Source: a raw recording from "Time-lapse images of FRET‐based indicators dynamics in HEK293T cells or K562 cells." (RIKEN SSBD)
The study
Clustered protocadherins are cell-surface adhesion proteins involved in neuronal self-recognition. The dataset tests FRET indicators of their binding between cells, comparing original with optimized linkers and matched with mismatched pairs.

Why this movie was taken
It is one of several recordings of a matched pair with optimized linkers. Two separately transfected live human HEK293T populations were mixed and imaged 24 h later. Both express a mouse γB2 chimera (EC2-EC3 from γA3) without its intracellular domain; one carries the donor mTurquoise2 in EC1, the other the acceptor Venus in EC5. Top, cyan: donor (405 nm excitation). Bottom, yellow: acceptor excited directly at 515 nm, not a FRET channel. Both panels show the same 27.6 x 7.2 µm field around one donor-acceptor cell contact, in a single confocal plane (60x). 60 frames, about 1.04 s apart, 0 to 61.5 s. Between frame 10 (9.3 s) and frame 11 (10.5 s), a brief full-power 515 nm pulse was aimed at an undrawn 2.8 µm circle, about 34% from the left and 42% from the top of each panel, to bleach Venus. Images are lightly smoothed and enlarged 3x (0.046 µm per pixel), with fixed contrast per channel and no drift or fading correction; the brightest donor pixels saturate. Temperature unknown.

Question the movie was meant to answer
Do donor and acceptor intensities at the contact change after the bleach pulse, where, and how do they evolve afterwards?

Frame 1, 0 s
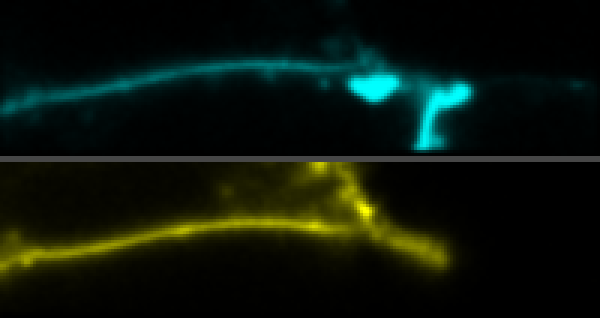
Two living HEK293T cells are holding on to each other through γ-protocadherin chimeras. Clustered protocadherins are known to bind in trans by aligning antiparallel through EC1-EC4, with EC2-EC3 contributing much of the specificity. Both cells carry γA3 EC2-EC3, so the pair should match. Antiparallel docking would bring mTurquoise2 in EC1 of one molecule close to Venus in EC5 of its partner, allowing FRET to quench the donor. Destroying Venus within a small patch should then brighten mTurquoise2 there, and any return of Venus would report how freely the molecules exchange along the junction.

Before the pulse, the contact is established: donor and acceptor run along the same thin, gently curved seam, as expected if partners from both membranes have gathered there. The donor membrane past the contact is much fainter, which supports enrichment by binding. Faint Venus haze places the acceptor cell above the seam and the donor cell below. At the contact's end, Venus-bearing membrane branches away, with one arm along the acceptor cell's own edge. The intense mTurquoise2 bodies on the donor side are probably internal stores or folded membrane; they are saturated, so changes there may be hidden. Co-localization alone does not prove FRET; the bleach must test it.

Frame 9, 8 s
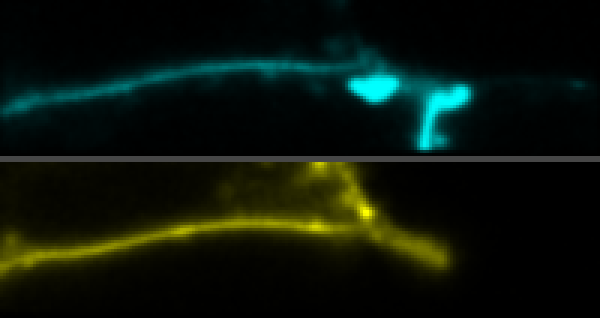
The junction holds a steady state through these last seconds before the pulse. The donor and acceptor seams keep their course, and neither shows a local step in intensity. The two membranes are therefore neither peeling apart nor visibly gathering more protein, although steady totals cannot show whether individual γ-protocadherin chimeras are fixed in place or constantly swapping partners. This makes the baseline useful: an abrupt, local loss of Venus with a matching rise in mTurquoise2 just after the pulse would be hard to blame on movement of the contact.

The donor cell's interior is less still. A small mTurquoise2 spot just beneath the membrane, near the contact's end, stays distinct for about 4 s and then fades into a diffuse smudge. It is probably a transport vesicle leaving the single focal plane; fusion with the membrane is possible, but no matching gain appears on the seam. The large donor-rich bodies barely move, which fits slow stores or folded membrane better than small trafficking vesicles.

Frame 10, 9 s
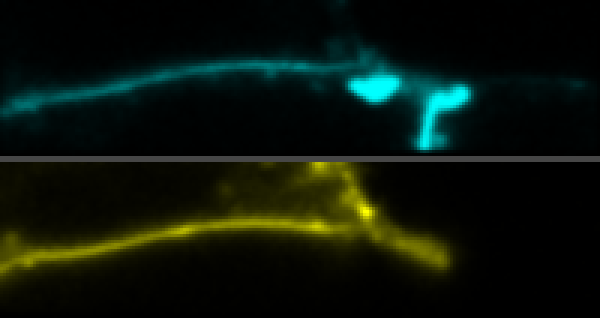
The junction did not visibly change over this last second before the pulse, so this is the reference state for the bleach. Along the stretch about to be bleached, mTurquoise2 and Venus still form one unbroken seam, with no gap or step in either, so both partner proteins are present where FRET will be tested.

The slightly brighter Venus spots on the seam and on the acceptor cell's own edge stay in place. They are probably local clusters or small membrane folds that last longer than a second, although molecules could still be moving in and out of them. In the donor cell, the mTurquoise2-rich bodies also hold their position, and slight differences at their edges are no more than frame-to-frame flicker. Whether the paired chimeras are close enough for FRET remains untested, because no Venus has yet been deliberately removed.

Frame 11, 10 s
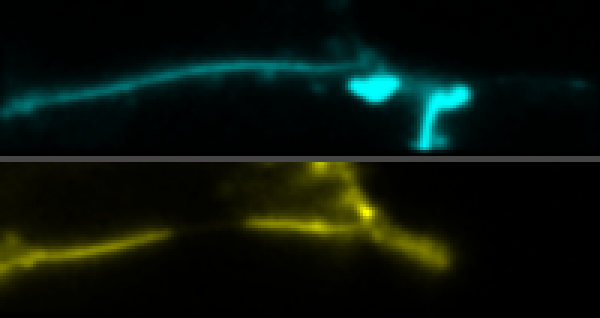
The pulse unquenches the donor: as Venus falls to about a tenth of its level along roughly 3.6 µm of the junction, mTurquoise2 rises at once by about 17% along the same stretch, while the seam on either side stays within about 1-2%. Frame-to-frame scatter of the donor seam is only about 1%, so this step is well outside flicker. It is what losing FRET would produce, and implies an apparent efficiency of about 15% averaged over paired and unpaired donors. EC1 of one chimera therefore probably lies within nanometres of EC5 on its partner, as antiparallel trans pairing predicts.

The donor seam runs unbroken, so the membranes have not parted, and a focus shift should not stop at the edges of the gap. Venus converted by light into a donor-like species is another possibility, but Venus haze and a faint spot inside the acceptor cell also fall by about half, along the light path, with almost no matching donor gain.

The gap exceeds the aimed circle by under a micrometre, probably from beam spread. Its edges are only about 1.2 µm broad, so bleached and unbleached acceptors have mixed little within a second.

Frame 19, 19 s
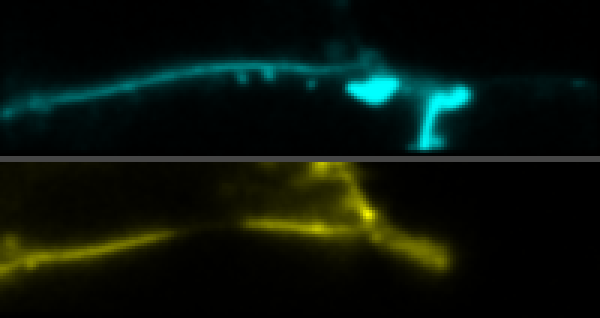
The junction keeps both marks of the pulse for 9 s: Venus stays dark over about 3.5 µm, and mTurquoise2 in that stretch stays about 18% above its earlier level relative to flanking seam. Donors whose acceptors were destroyed thus remain unquenched, as expected if few intact acceptors arrive. The gap's edges have not advanced. A freely diffusing membrane protein would probably have filled in more by now. These chimeras lack an intracellular domain, so cytoskeletal anchoring through it is unlikely; trans binding, perhaps in an array, is the likelier restraint. Clustered protocadherin γB4 without its intracellular domain assembles into ordered arrays between HEK293 cells (PMC11830823). Venus outside the gap has dimmed by about a tenth, probably bleached by imaging.

The donor cell shows more activity just beneath the membrane: a blurred spot sharpens by 14 s, a seam-attached bump grows more distinct, and another spot emerges near the gap's edge from about 15 s. No matching Venus spots appear, so these are probably donor-cell vesicles or membrane folds moving into focus, rather than unquenched pairs. Whether they are being delivered or internalized is unclear.

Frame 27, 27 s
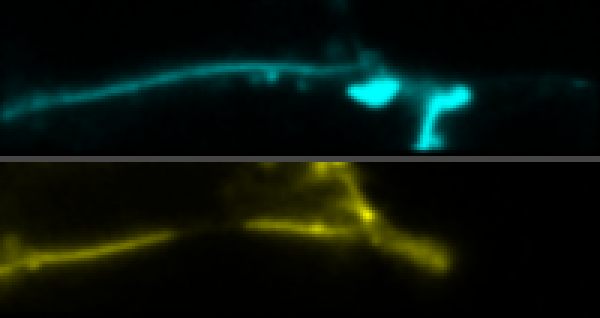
The γ-protocadherin junction stays locked: 17 s after the pulse, the middle of the Venus gap is still dark and its edges have not moved inward since 19 s. Freely mobile membrane proteins, with typical diffusion of around 0.1 µm²/s, should have encroached well over a micrometre by now, so most acceptors at this contact are probably much slower. Nor has Venus appeared within the gap in discrete patches, so delivery of fresh acceptor from inside the cell has been negligible. mTurquoise2 beside the gap stays about 16% raised against flanking seam, so donors there are still largely without working acceptors, which fits FRET lost at the pulse.

Just beneath the donor membrane, things are less static. The spot near the gap's edge becomes fainter and intermittent and, from about 20 s, works its way some 0.8 µm toward the attached bump, while another drifts about 0.4 µm toward the gap, blurring as it goes. The bump stays on the seam. The first two behave like vesicles or folds shifting through focus; neither visibly merges with the junction.

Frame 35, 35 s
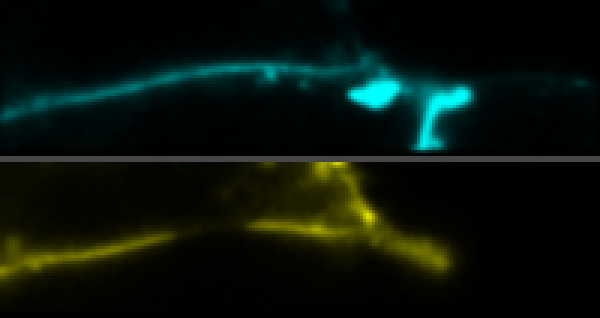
The junction still keeps its bleached and unbleached Venus apart 25 s after the pulse: the gap is about 3.5 µm wide, as it was at first, with a dark middle. That implies very slow exchange for most acceptors, probably well under 0.01 µm²/s, although a small mobile fraction could hide in the faint trace inside the gap. Trans binding remains the favoured restraint, but no unbound membrane was bleached for comparison. mTurquoise2 beside the gap remains about 15% above its pre-pulse level relative to flanking seam, so the unquenching persists with the missing Venus.

The Venus cluster on the seam, between the gap and the contact's end, dims only in step with the seam around it. It is therefore holding together: the loss is best explained by imaging bleaching, which also dims Venus on the acceptor cell's own edge.

Beneath the donor membrane, the drifting smudge sharpens by about 30 s and then stays put. This supports a vesicle or fold moving through focus, without visible fusion. The attached bump persists.

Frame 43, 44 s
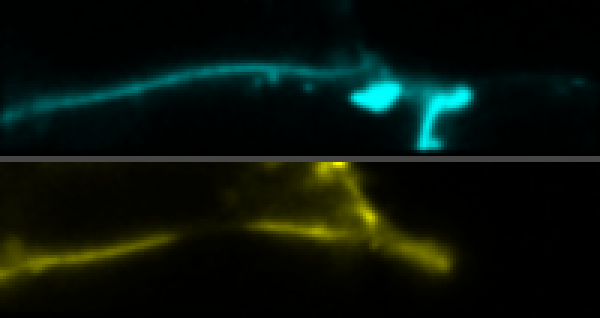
The γ-protocadherin junction is still locked 34 s after the pulse. The Venus gap stays close to 3.6 µm wide, its middle is dark, and neither edge has advanced inward since 35 s. The longer wait strengthens the case that most acceptors are held in place, probably by trans binding. If FRET was lost, mTurquoise2 should stay brighter for as long as Venus stays dark, and it does: the donor beside the gap is still about 15% above its pre-pulse level relative to flanking seam. Step and plateau together make a passing focus change an unlikely cause.

Beneath the donor membrane, a spot sharpens near the gap's edge at 36 s and blurs. One reappears there at about 42 s and shifts some 0.7 µm toward the attached bump within 2 s, which looks like a vesicle approaching it, if it is the same spot throughout. Another spot appears on the seam well outside the gap at about 39–41 s, then weakens, without a matching change in Venus. The Venus cluster nearer the contact's end keeps its contrast against the seam, so it has not dispersed.

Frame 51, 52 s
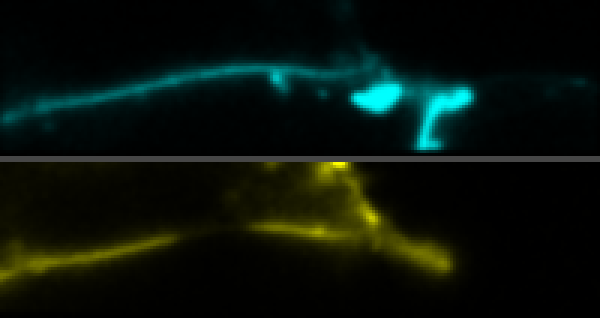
The donor cell is now actively reshaping or moving membrane beside the junction, while the γ-protocadherin contact itself stays locked. The mTurquoise2 bump attached to the seam, about 1.2 µm outside the Venus gap, brightens by roughly half between 44 and 49 s, soon after a spot had moved toward it. By 49 s it extends a short tail into the cell; at 50 s a distinct spot sits at the tail's end, then merges again into an elongated, dimmer bump by 52 s. A vesicle joining or passing behind the bump could explain this, as could a tubule or fold forming. No matching Venus appears in it, so intact donor-acceptor pairs are probably not being pulled in together, and its location beside unbleached Venus argues against bleach-induced unquenching.

The separate spot nearer the large body moves about 0.6 µm away from the gap and slightly deeper, mostly after 48 s. Its sustained direction suggests a transported vesicle, although the track is short.

At 42 s after the pulse, the Venus gap remains dark-centred with no clear edge advance. mTurquoise2 beside it is still about 13% raised against flanking seam, so most of the unquenching persists.

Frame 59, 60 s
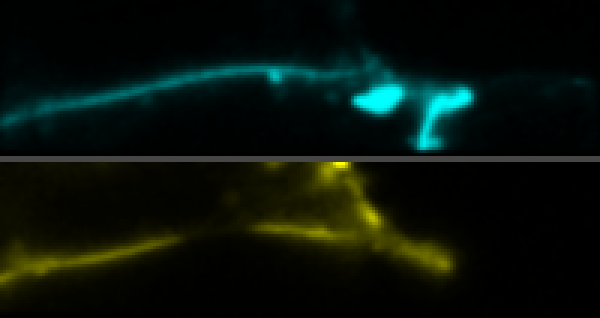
The donor cell appears to release a small membrane carrier from the bump beside the junction. The bump's mTurquoise2 tail gives way to a separate spot by 55 s, which travels about 1 µm away from the Venus gap and back to the seam by 58–60 s, while the bump remains and falls back to about the brightness it had before 44 s. This favours a vesicle or tubule fragment leaving the bump, and it could equally be a vesicle that had joined the bump earlier and now moves on. The spot's weak swelling on the seam could mean docking or fusion, but one focal plane cannot show membrane merger. The other spot, nearer the large body, moves a further 0.4 µm or so and dims, probably leaving focus.

The junction itself stays locked 50 s after the pulse: the Venus gap is still about 3.6 µm wide, dark in the middle, without clear edge broadening. Donor membrane traffic therefore continues beside acceptors that barely exchange. The Venus cluster on the seam keeps its contrast as all Venus fades, pointing to imaging bleaching.

mTurquoise2 beside the gap is still about 11% raised, down from 18%. Imaging probably accounts for part of the decline, by bleaching donors everywhere while also bleaching Venus, and so relieving quenching, in the flanks.

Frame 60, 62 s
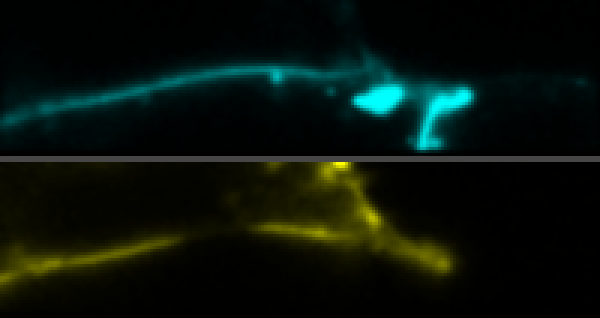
The γ-protocadherin junction ends the recording still locked. At 51 s after the pulse, the Venus gap is about 3.6 µm wide and dark in the middle, so acceptors there have barely been replaced. Trans binding remains the likely restraint, but neither unbound acceptor nor donor mobility was tested.

Beneath the donor membrane, the weak swelling where the carrier reached the seam flattens into it, while the bump it left behind persists. Fusion followed by spreading is possible, but so is departure from the focal plane, and there is no visible burst to favour fusion. The spot near the large body sharpens again, about 0.3 µm closer to the seam, which supports the earlier reading that it had dimmed by leaving focus.

The mTurquoise2 seam shows no new gap-matched change: averaged over the last seconds, the donor beside the gap remains brighter than before the pulse, by roughly a tenth against flanking seam. The movie therefore shows slow acceptor exchange and a donor rise matched to the Venus loss, which together support FRET between partners held across the contact.

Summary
Two HEK293T cells adhere through γB2 chimeras that probably pair in trans through matching γA3 EC2-EC3. mTurquoise2 and Venus share one thin seam, and donor signal is much fainter on membrane beyond the contact, which fits enrichment by binding. The seam was steady from 0 to 9.3 s. The pulse then cut Venus to about a tenth over about 3.6 µm, seen at 10.5 s, and mTurquoise2 rose at once by about 17–18% along the same stretch but not beside it. This fits loss of FRET between partners on the two cells. The gap stayed dark in the middle and equally wide to 61.5 s, and the donor stayed raised. Most acceptors therefore exchange very slowly, probably restrained by trans binding and perhaps by array assembly. Meanwhile the donor cell kept moving membrane below the seam: a spot neared a bump outside the gap at 42–44 s, the bump brightened and extended a tail by 49 s, and by 55 s a separate spot was leaving it. That spot reached the seam at 58–60 s, then flattened into it or left focus.

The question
Yes, both intensities change at the contact, in the same place. Venus falls abruptly between the 9.3 and 10.5 s frames, only slightly beyond the aimed circle, and its gap does not narrow; the middle goes from about 13% to 16% of flanking seam. mTurquoise2 steps up over the gap in that same frame, far outside its 1% pre-pulse scatter, while flanking seam stays within about 1–2%. The apparent FRET efficiency is about 15%, an average over paired and unpaired donors. The excess over flanking seam then eases from 18% to about 11% by the end. Little of that need be returning Venus; imaging also bleaches Venus elsewhere by about a quarter, which should relieve quenching in the flanks, and probably bleaches some donor. Two other recordings of this matched pair show similar steps of about 16–20%, and a third a smaller one. Two recordings of mismatched pairs show no comparable clear, lasting rise, although moving membrane limits that comparison. Converted Venus is unlikely to explain the step, because bleached Venus inside the acceptor cell leaves almost no donor gain, but an acceptor-only control is not available here.

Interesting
1. Acceptors stay locked although the chimera lacks its intracellular domain. Extracellular binding could suffice: γB4 without its intracellular domain forms ordered arrays between HEK293 cells (PMC11830823). I am confident about slow exchange but only moderately about its cause. Bleach unbound acceptor membrane, a mismatched pair and cis-interface mutants, and bleach the donor too.

2. The donor-side bump brightens, seems to shed a carrier without visible Venus, then returns to its earlier brightness. Donor-only membrane might be recycled while paired protein stays put, or a vesicle may simply have passed through. Confidence is low, because focus changes could mimic both. Test with fast volumetric imaging, a pH-sensitive surface tag and dynamin inhibition.

3. The contact shifts slowly toward the donor cell, by nearly 0.6 µm at the end farther from the branch and about 0.3 µm beside the gap, and slides about 0.3 µm along itself toward the branch. Both labels move together, and the gap keeps its width. The cells may pull on a mechanically coupled junction. Confidence is low to moderate: uneven movement argues against simple stage drift, but the slide is shared by the branch and the acceptor tip, and tilt or focus drift remains possible. Test with fiducial beads, z-stacks and myosin inhibition.

